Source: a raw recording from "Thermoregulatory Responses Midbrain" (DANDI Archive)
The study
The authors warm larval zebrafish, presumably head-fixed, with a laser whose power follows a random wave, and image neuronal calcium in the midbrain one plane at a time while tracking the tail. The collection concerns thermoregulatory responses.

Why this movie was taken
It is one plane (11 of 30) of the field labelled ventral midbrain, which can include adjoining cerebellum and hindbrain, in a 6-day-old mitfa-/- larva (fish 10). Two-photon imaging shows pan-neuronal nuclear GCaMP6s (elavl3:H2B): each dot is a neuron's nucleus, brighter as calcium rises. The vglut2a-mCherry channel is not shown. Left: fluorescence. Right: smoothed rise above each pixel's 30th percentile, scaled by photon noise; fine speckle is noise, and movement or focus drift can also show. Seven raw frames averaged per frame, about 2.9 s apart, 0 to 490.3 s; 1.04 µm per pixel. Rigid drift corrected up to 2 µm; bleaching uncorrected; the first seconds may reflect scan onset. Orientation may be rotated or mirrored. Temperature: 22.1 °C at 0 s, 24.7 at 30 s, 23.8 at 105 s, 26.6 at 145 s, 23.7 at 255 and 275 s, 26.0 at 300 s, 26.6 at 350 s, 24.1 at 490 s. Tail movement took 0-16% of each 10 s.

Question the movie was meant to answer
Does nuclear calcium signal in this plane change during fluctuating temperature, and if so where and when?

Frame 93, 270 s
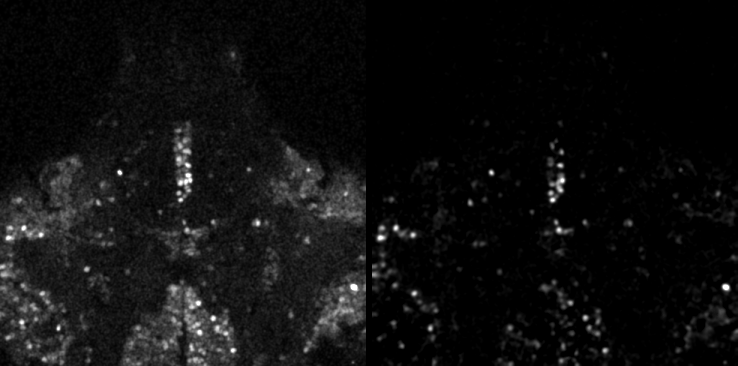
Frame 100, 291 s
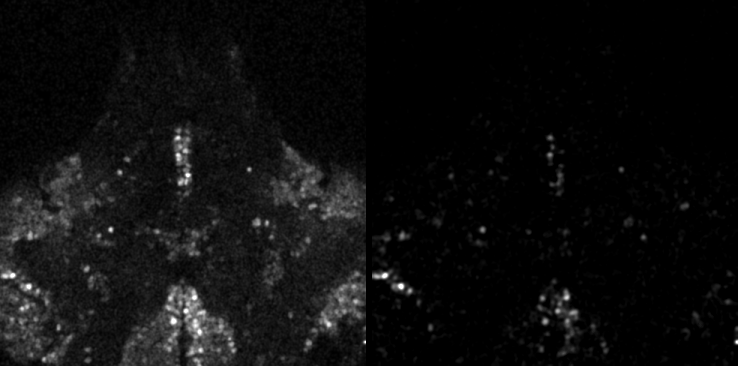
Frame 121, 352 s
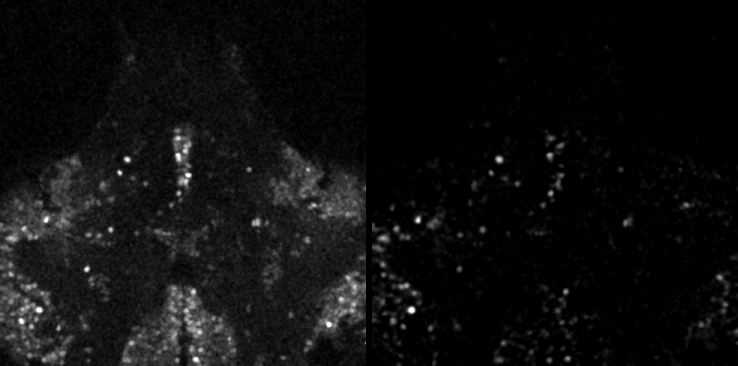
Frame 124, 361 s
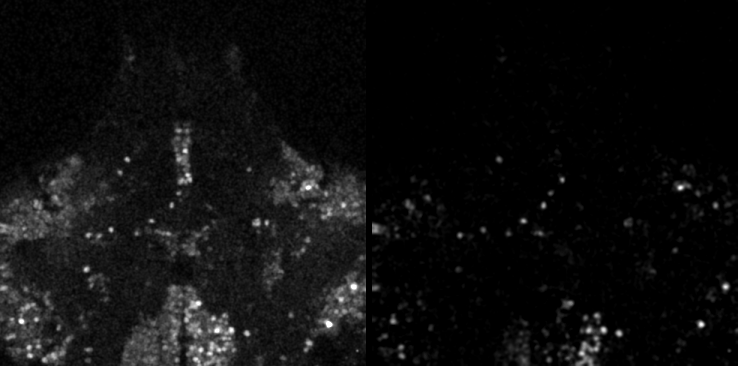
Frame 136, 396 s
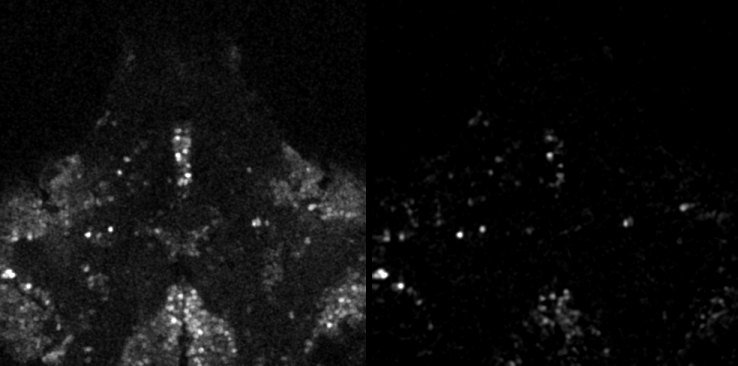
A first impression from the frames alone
Column and band rise with cooling only after the first long warm period. Seen: both populations are elevated at 223-282 s, then near 385, 408, 440 and 470 s, each in a cooler spell, and fall on rewarming. They stayed quiet at similar absolute temperatures near 40-60 and 100-110 s. Seen: the column's hindbrain half holds much of the elevation before about 208 s and loses it after. Inference: absolute cold alone does not explain this. The cells could report temperature relative to recent history, since the fish had just spent about 70 s mostly above 25 °C, or the response could be gated by state. The rival is slow depth drift that brought different nuclei into the plane, plus heating that moves the tissue. The lack of measurable lag reported in the summary favours the rival, because nuclear GCaMP6s is slow.

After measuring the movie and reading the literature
Late cold response probably revealed by focus shift
Nuclei along the brain's midline seem to start responding to cooling halfway through the recording, but the imaged slice itself appears to change at that time, so the movie does not show that earlier warmth switched the response on, and whether those nuclei truly respond to cold remains open.

The decisive tests could not be run: no mCherry, neighbouring plane or stabiliser record was available. One test of my first reading came out against it, and I have narrowed the claim.

The reader saw something real. A paired midline column, probably raphe, and a band beyond a dark oval, probably the interpeduncular nucleus (identities inferred), are dull at 24 °C early and bright at 24 °C later. All five named cool spells show it. After 208 s temperature correlates at -0.85 and -0.76; before, it does not do so negatively.

Why did it start late? Most likely because the section changed. The rostral-tip and line nuclei were barely visible earlier. The band is a V early and a straight line later. Away from both, 13 of 222 nuclei disappear and 18 of 243 appear by 243-283 s, against 1 and 3 between early windows. The change was under way at 185-205 s, still at 25.6 °C, so it did not wait for cooling. Against this, turnover is smaller when early frames are compared with 455-490 s, other movies also turn over, the quietest pixels give only marginal support, and movement increases from about 140 s, so a change of brain state may contribute.

Why does it follow temperature afterwards? This stays open. If heating refocused the whole field, outside nuclei should come and go with warm and cool spells. After 300 s they do not: 2 of 235 lost, 1 of 226 gained. An outside pattern learned in one part does not predict the column in the other (r = -0.03 and 0.27). Within the column and band, neighbours oppose each other (V arms against line -0.74, rear against front -0.62). Local tissue movement or genuine mixed warm- and cold-excited nuclei would both do this. The source paper reports cold-excited cells in mid- and hindbrain.

Fish 24, the one comparable movie of four opened, also reorganises near a warm step at 105 s: one rim averages 0.119 before and 0.060 after. It shows no late cooling-locked rise.

'First' warm period needs care: this is plane 11, and the authors ran about 495 s of random wave per plane, so if planes were taken in order the fish had had ten.

Could processing have produced it? I measured the left fluorescence panel, not the baseline-subtracted one. Averaging seven frames and rigid xy correction should not create it, but neither corrects depth. A history model fits 78% of the variance; temperature with slope switched on at 180 s fits 85%. Adaptation is not established. PMC10310322 names heating-induced expansion as an artefact it stabilised against.

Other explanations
1. Temperature relative to recent history: T minus a 100-150 s mean explains 78% of column variance against 19% for T alone, but T plus a step at 180 s explains 74% and T with slope switched on at 180 s 85%; for the band 49% against 64%. Not separable in one recording. About 8%.
2. State gating: tail movement rises from about 140 s, when the slow change starts (a check and record), so a change of state could explain part of the field-wide change. Against: after 208 s column against movement r = 0.12, and it does not readily explain nuclei that were not visible. About 15%.
3. Cold-excited nuclei revealed once drift put them in focus: compatible with every measurement here, including the missing field-wide refocusing after 300 s. About 50% for Part 2.
4. Temperature-locked local depth movement: fits opposed pairs and no lag; not seen field-wide. About 45% for Part 2.
5. In-plane drift: local shift SD 0.3 px or less, though the column patch's y shift follows T (r = 0.79 after 208 s), which changing brightness within the patch could produce. Unlikely.
6. Bleaching or global brightness: neuropil mostly within about 10%, with brief peaks near 20%. Rejected.

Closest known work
PMC10310322 (opened, passages) is nearest: same dataset, cold-excited cells in mid/hindbrain, expansion named as an artefact to be stabilised against. Left as new would be only the minutes-long dependence on earlier warmth, which this movie does not establish. PMC7318612 (opened, abstract and key points): axial shifts of several µm alter apparent activity-behaviour correlation in two-photon imaging; same kind of artefact, but mouse synapses and running.

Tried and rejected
My first reading, that the whole field refocuses with each warm and cool spell, was tested after 300 s and failed; I withdraw it. The earlier held-out r = 0.78 between outside field and column came from frames after 282 s, which include the fall at 282-300 s; it does not generalise between 300-400 and 400-490 s. Zero lag is not decisive: temperature is modelled from laser current and frames are 2.9 s. History models fit no better than temperature plus a step with changed slope. Registration of seven patches failed on an argument in a check and was rerun in a check. Searches for history-dependent cold neurons found no match in the results seen.
Tests the claim needs and that could not be run: the mCherry channel, planes 10 and 12, the raw z-stabiliser record, and a repeat of the same cooling without prior warmth.

